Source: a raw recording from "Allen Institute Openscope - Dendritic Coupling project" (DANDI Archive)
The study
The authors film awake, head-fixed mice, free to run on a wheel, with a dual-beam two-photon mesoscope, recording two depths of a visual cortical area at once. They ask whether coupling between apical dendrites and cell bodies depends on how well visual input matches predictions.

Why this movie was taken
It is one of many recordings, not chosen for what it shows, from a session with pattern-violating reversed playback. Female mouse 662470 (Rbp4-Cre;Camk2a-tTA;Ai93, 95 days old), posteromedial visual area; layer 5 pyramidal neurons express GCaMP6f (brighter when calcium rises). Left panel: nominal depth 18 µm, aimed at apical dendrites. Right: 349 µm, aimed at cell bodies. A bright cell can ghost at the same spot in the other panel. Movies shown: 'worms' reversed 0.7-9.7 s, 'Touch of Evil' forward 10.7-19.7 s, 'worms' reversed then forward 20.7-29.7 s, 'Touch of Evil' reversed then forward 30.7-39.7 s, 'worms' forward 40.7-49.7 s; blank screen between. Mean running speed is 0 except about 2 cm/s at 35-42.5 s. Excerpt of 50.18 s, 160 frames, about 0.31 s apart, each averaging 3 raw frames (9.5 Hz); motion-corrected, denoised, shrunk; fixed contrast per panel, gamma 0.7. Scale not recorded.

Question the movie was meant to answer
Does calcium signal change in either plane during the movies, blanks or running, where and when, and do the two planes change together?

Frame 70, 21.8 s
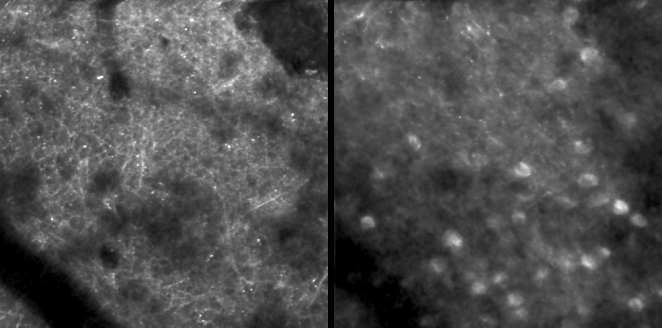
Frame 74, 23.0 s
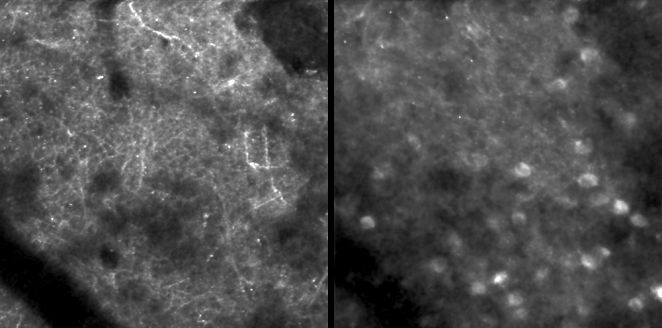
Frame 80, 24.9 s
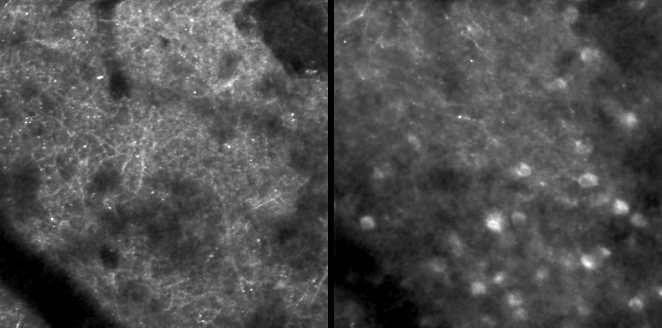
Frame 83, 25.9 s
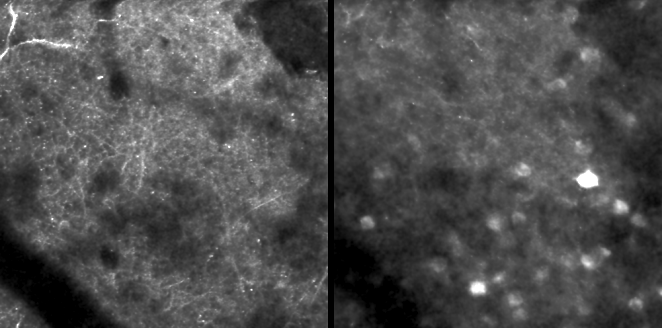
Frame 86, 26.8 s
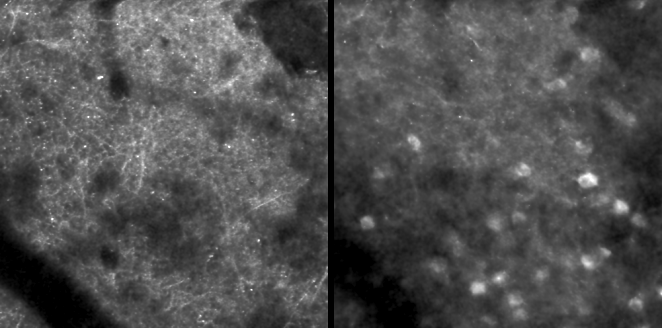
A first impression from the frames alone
Widely separated tuft branches fill together, then a different set fills within a second. Seen: branches in at least two distant parts of the mesh rise together at 22.7 s and brighten at 23.0 s, are near baseline by 23.4 s, and another set lights at 23.7-24.0 s. Much of the rest of the movie has single-branch events or none. Inference: one broad tuft may have produced a global dendritic event, or several neurons' tufts were recruited together, perhaps by superficial feedback or a brief network state. Established: backpropagating bursts and dendritic calcium spikes can fill many branches of one tuft, so simultaneity alone does not distinguish these.

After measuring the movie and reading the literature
Separate dendrite branches flash together, then others do
Near the brain surface of an awake mouse, a spread-out set of nerve-cell branches brightens together for about half a second and a different set does so within a second, which may be the input tree of one cell filling as a unit, a known event, though this clip cannot rule out several cells firing together.

The observation holds. In the shallow plane a process at the top, a box-like set on the right and a branch below it rise together at frames 73-74 to about 30% above baseline and are nearly back at frame 75. A disjoint set in the lower left follows at frames 76-77. Motion, repeated frames and deep-plane ghosts do not account for it. Frame 72, inside the stated window, shows yet other branches.

Whether this is one cell or several is not settled. The deciding tests cannot be run, and the one that could was weak: detached branches with similar onset fired together again in 251 of 1639 cases (15%), against 142 of 1511 (9%) with dissimilar onset. At least half of a multi-branch group re-fired together in 19 of 93 frames in the five other movies, and all of it in 2. In this clip none of the four such groups fired again.

For group A there is some evidence of common membership. A layer 5 tuft crosses a thin section as detached pieces, and pieces of one cell should share time course. The main branches have onset shares of 0.28-0.40, like parts of one connected branch, and outside the event their small fluctuations correlate at 0.37 between top process and box, against medians of 0.17 and 0.11 for A with other groups. Group B lacks this: 0.07 within B. Patches starting earlier or later than the rest in both groups probably only share the bin.

Other movies show both possibilities. In V1 of the same mouse a process and a detached fork fire at frame 127 and again at 134. In the Gabor session two trees light in frame 64 and only one returns at frame 100. A right-edge cell body in the deep plane has its only large event in step with A, but chance template matches occur at 21% of positions, three at once at 1%.

The succession needs no special state: event frames are no more clustered than random (p=0.76), and the earlier showing of the same clip gave no response.

Processing matters. Averaging three frames can make events up to 0.3 s apart look simultaneous, denoising may reshape rise and decay, and 480 of 37408 raw frames leave little chance to see a repeat. These could create the apparent simultaneity, not the branches themselves.

Tuft-wide filling is established in traced V1 neurons (PMC6974354), and the one-or-two-cells ambiguity is stated for barrel cortex (PMC7001879). The record does not report this event. I put one tuft for A's main branches at 55% and leave B open; trunk, parent cell and spike type are untested.

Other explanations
(1) Two or more tufts active in the same 0.3 s bin, by shared drive or by chance: about 38% for A's main branches, about 55% for B. For: most multi-branch groups do not re-fire as a set; outlier timings; Gabor frame 64; three deep-plane blobs match A's time course, a number reached at 1% of template positions. Against: A's residual correlations exceed those with B and C. For B the one deep-plane match is no more than the 21% of shifts give. Branch-event frames are not clustered in time (scan maximum 4 in 16 frames, null 4.0, p=0.76), so no burst state is needed for one group to follow another.
(2) Stimulus-locked recruitment, about 4%. Against: at the matching phase of the first reversed 'worms', A is at most 0.036 and B at most 0.018. One repeat only.
(3) Artefact making the branches light, about 3%. Against: checks. Apparent simultaneity is a separate matter: 3-frame averaging hides delays up to about 0.3 s.
(4) Traffic from A to B: one instance at 0.3 s, not testable.

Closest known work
Nearest: PMC6974354 (opened, passages). V1 layer 5 tufts, sparsely labelled and traced: branches of one neuron correlate at r=0.92, fewer than 3% of transients are branch-specific, and another neuron's branch in the same field has its own trace. Same: many tuft branches filling together. Different: dense labelling, PM, 3 Hz, no tracing. Left as new: nothing established; only the unproven possibility of several tufts within 0.3 s.
PMC7001879 (opened, passages): tuft-wide events in barrel cortex; states that some putative trees may be two highly synchronised neurons, the same ambiguity.
PMC11677229 (opened, passages): segmented tufts over 100 um across in barrel cortex, read as tuft-wide calcium spikes.
PMC10192216 (opened, passages): its segmentation allows discontinuous segments in one ROI and suggests many ROIs may be independently active segments of the same neurons.
Search result only, not opened: PMC13612898.

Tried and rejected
- Earlier draft put one tuft per burst at 70% on matching onset. The pair test gave 15% versus 9%, so the claim was narrowed to A's main branches and lowered to 55%.
- Earlier draft counted mouse 647715 frames 154/12 as a whole-group repeat. The maps show only the upper pieces at frame 12, while lower ones reappear at frame 112: a partial, split repeat. Gabor 64/100 is also partial.
- Random-placement null for top-box correlation (null mean 0.00, 0 of 300 above) is too lenient because random masks need not sit on structures; A-B and A-C pairs are used instead.
- Temporal burst of events: p=0.76.
- Repeat to the same visual clip: none.
- Crosstalk and motion: not supported.
- Circular-shift synchrony, p about 0.001 in all six movies: inflated by fragments of one branch, so not evidence for multiple neurons.

